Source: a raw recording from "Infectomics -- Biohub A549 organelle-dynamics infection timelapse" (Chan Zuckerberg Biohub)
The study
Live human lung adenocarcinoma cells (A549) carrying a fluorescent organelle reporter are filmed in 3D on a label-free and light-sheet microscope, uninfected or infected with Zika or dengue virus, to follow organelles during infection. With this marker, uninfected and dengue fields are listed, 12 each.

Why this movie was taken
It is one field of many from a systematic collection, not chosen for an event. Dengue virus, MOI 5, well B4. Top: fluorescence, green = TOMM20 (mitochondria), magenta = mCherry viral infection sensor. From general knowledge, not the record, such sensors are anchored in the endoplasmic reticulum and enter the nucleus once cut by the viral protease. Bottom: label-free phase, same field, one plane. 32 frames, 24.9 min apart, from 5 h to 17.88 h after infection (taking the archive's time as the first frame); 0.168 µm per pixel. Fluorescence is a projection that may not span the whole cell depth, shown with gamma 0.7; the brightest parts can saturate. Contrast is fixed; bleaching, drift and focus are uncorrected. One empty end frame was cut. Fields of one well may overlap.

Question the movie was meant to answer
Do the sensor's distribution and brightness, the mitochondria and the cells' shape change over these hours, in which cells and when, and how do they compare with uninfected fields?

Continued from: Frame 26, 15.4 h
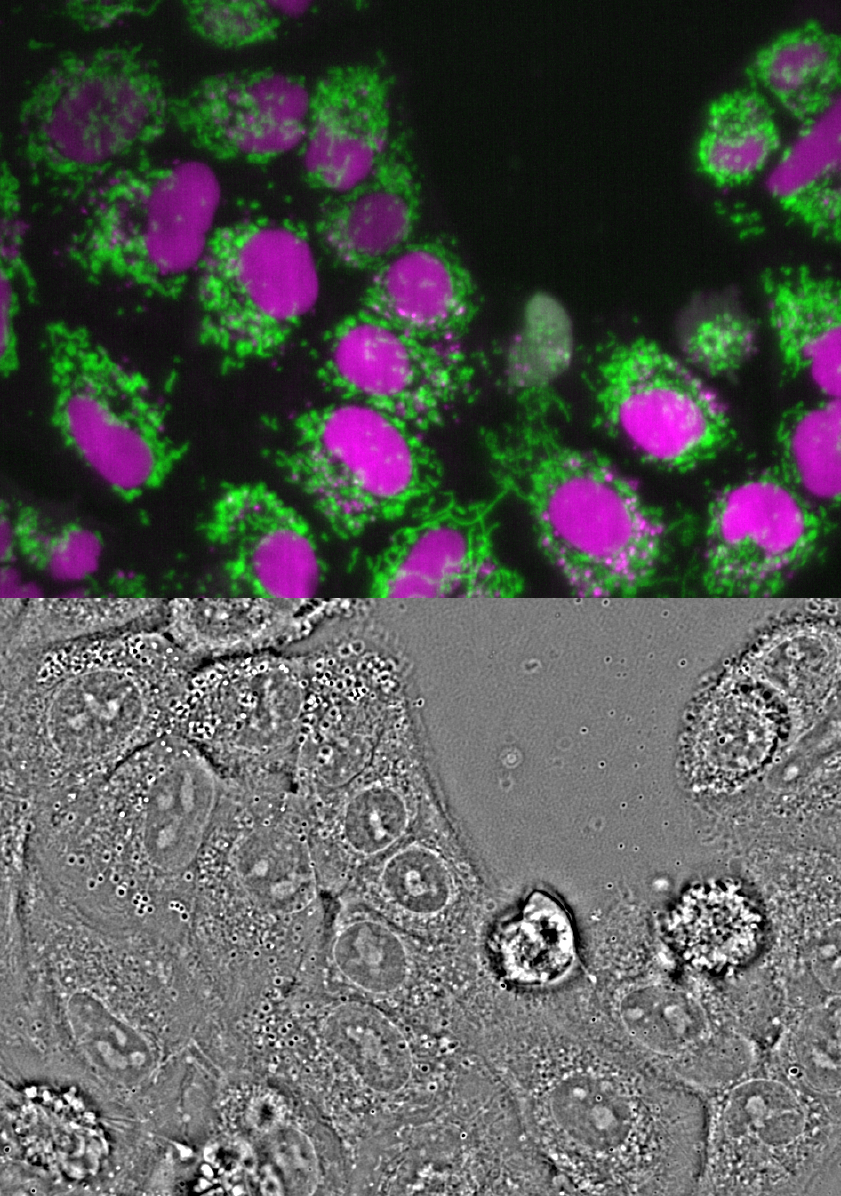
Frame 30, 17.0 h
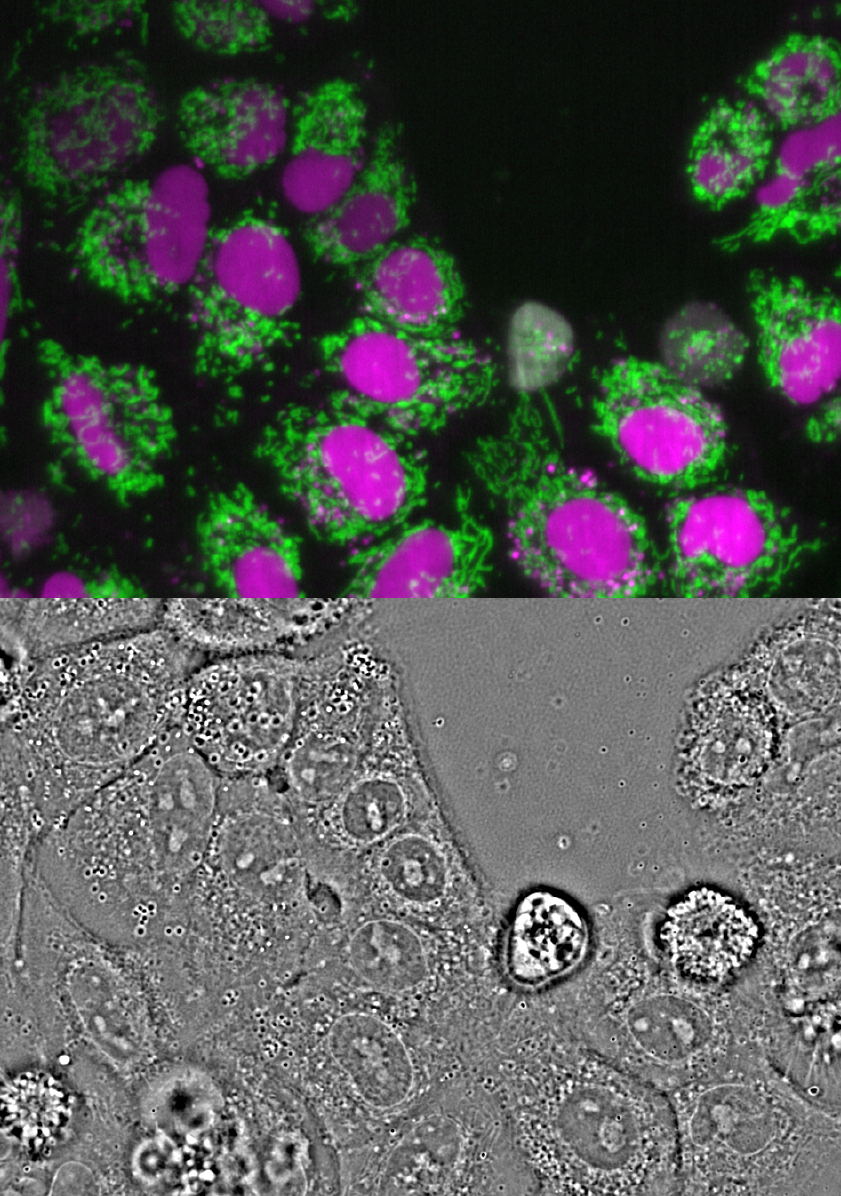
A fifth cell probably dies at the right edge. At 16.6 h the lower of two touching nuclei is still filled with mCherry; by 17.0 h that nucleus has gone and a granular, bleb-like cluster with short TOMM20 fragments stands there. Mitosis could also release the reporter, and the field edge hides part of the cell, but the earlier dividing cells were smooth ovals, so death fits better. The pair appears to be the two daughters of the cell that divided here around 10 h, so recent division does not protect a cell.

The older corpses are losing their contents. In the lower-left one mCherry turns from a compact nucleus into a dim haze by 16.2 h, as expected if nuclear and plasma membranes fail, and the bottom one now has swollen, pale vesicles, suggesting secondary necrosis. TOMM20 puncta fade in the corpse right of the gap.

Survivors keep threaded mitochondria and nucleoli. The cell below the gap tip sends a long mitochondrial strand to the first corpse's base, while the bright cell at the gap's right side extends threads along its margin. Sensor translocation looks complete: nuclei are filled, the interior cytoplasm holds only puncta, and brightness changes little. Dying and surviving cells alike came from this filled population, so the sensor does not show which cells will die.

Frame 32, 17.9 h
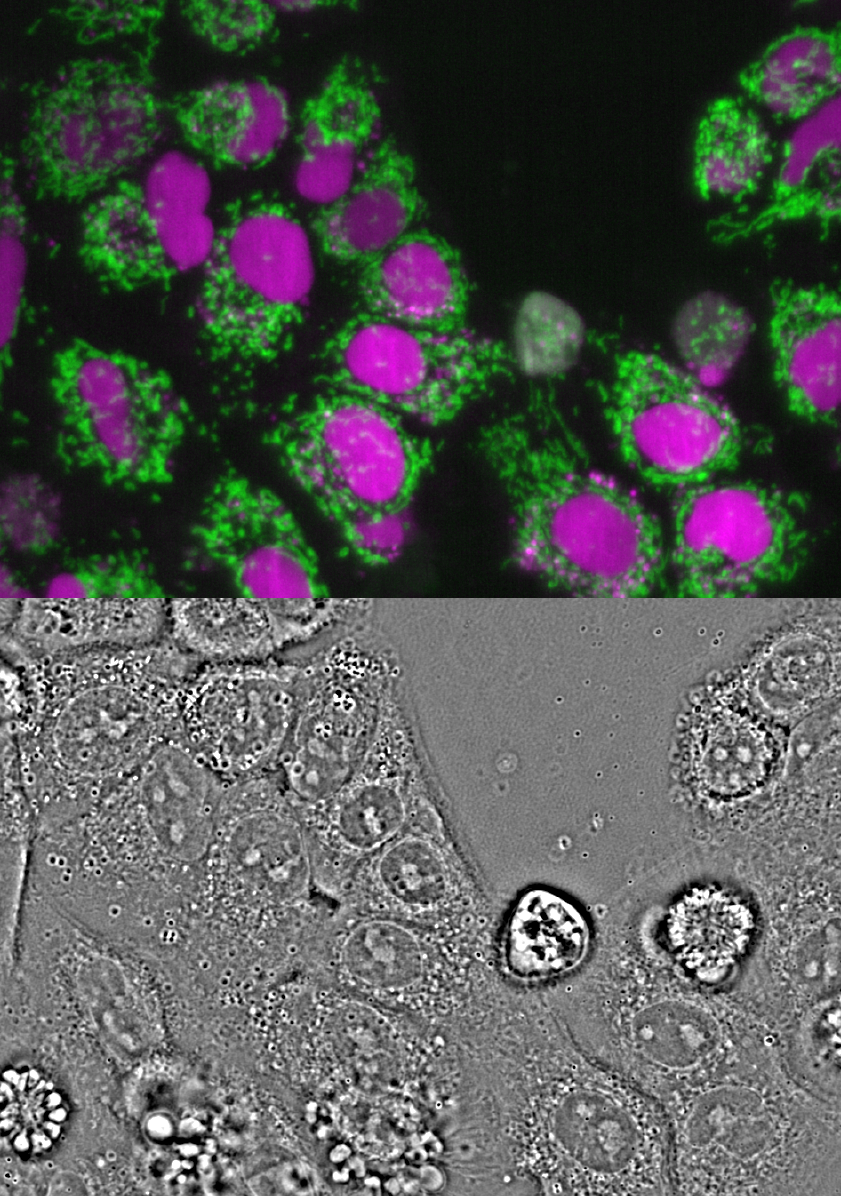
A sixth cell dies, so loss continues to the end of the movie. The bottom-edge cell with long, branched threads, one of the daughters of the bottom-edge division, keeps a smooth, filled nucleus and long threads at 17.5 h. By 17.9 h it is a blebbing cluster with a shrunken, still mCherry-filled nucleus and short TOMM20 pieces, the apoptosis-like pattern of earlier deaths. Again, fragmentation appears only with collapse at this sampling, and the nucleus did not brighten first. Long threads therefore do not mark a cell as safe.

The lower-left corpse swells into a rosette of pale vesicles, consistent with secondary necrosis. The corpse right of the gap gains a compact mCherry body at its lower edge, perhaps a retained fragment turning into view.

Survivors keep mitochondrial networks and nucleoli. Their nuclei remain filled and unequal in brightness, with no ER haze returning, so the freed sensor stays nuclear while many nuclei dim slightly, probably through bleaching or focus. Uninfected fields of the same age still have dark, rimmed nuclei and no corpses like these. Over these hours the infected cells have gone from sensor translocation and division to scattered death, which fits dengue as the driver.

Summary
Dengue virus makes its protease at the ER. There it can cut an anchored mCherry sensor and free it to enter the nucleus, while TOMM20 reports mitochondrial shape. At 5.0 h these cells form a spread epithelium in two states: at least four interior cells hold the sensor as an ER haze with a rim around a dark nucleus, while most others already have filled nuclei. From 5 to about 13 h the interior cells change one after another from the first state to the second. Their nuclei brighten about three-fold, reaching half of this rise near 7.5, 8.5 and 11 h in three neighbours, as the haze between them falls to about a quarter. From 8.3 to 10.8 h, five cells divide: reporter spreads through the cell as the nuclear envelope breaks down, then refills the daughter nuclei. From 12.5 h, six cells die (one probable at the field edge), most with apoptosis-like blebbing, and some corpses later swell as in secondary necrosis. Neighbours survive, and some extend mitochondria toward the corpses.

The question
The sensor does redistribute, and it fits protease cleavage. Nuclei gain while cytoplasm loses, which bleaching, focus or extra synthesis would not readily produce. In four uninfected fields of one other well, nuclei stay about as dark as or darker than their cytoplasm throughout, even after division; here filled nuclei become several times brighter than theirs. Nuclear filling at 5.0 h therefore probably marks cells already infected, earlier than the roughly 8 h reported for a similar reporter in another cell line (PMC9640912). One nucleus beside the gap stays dim but is filled, so it probably expresses little sensor. Surviving cells keep mitochondrial networks, although some look shorter and sparser by 17.9 h; TOMM20 also dims in uninfected fields, and clear fragmentation accompanies mitosis or death. Dengue protease can cut mitofusins (PMC4696832), but no early fragmentation is evident here. Shape changes through mitosis (8.3 h) and death (12.5, 15.4, 17.9 h). Uninfected fields show divisions but no such deaths, and a second field of this dengue well shows both filled nuclei and deaths. Dengue is thus the likely driver, although wells were not replicated and filled nuclei are common to dying and surviving cells.

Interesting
1. Mitosis disperses nuclear mCherry, which rapidly returns in daughters, whereas uninfected daughters keep dark nuclei. Reporter already cut is probably re-imported, so the return records earlier cleavage rather than new infection. I am fairly confident; dividing cells with a protease-resistant sensor or a protease inhibitor would test it.

2. Some dying cells lose nuclear mCherry before TOMM20, most clearly the one right of the gap between 14.6 and 15.0 h. Soluble protein may leak while membrane-bound protein stays. The order is fairly clear there, the mechanism less so; later diffuse signal may be autofluorescence. A membrane-impermeant dye, a caspase reporter and caspase inhibition would time the leakage and test apoptosis.

3. Refractile granules thin out between interior cells from 5.0 to 17.9 h, but persist in upper cells. If they are lipid droplets, this could reflect the autophagy-dependent droplet consumption reported in other dengue-infected cells (PMC3185800). My confidence is low, because two granule-rich cells died, and movement and focus also matter. Neutral-lipid staining in 3D, with infected, uninfected and lipophagy-blocked cells, would test it.

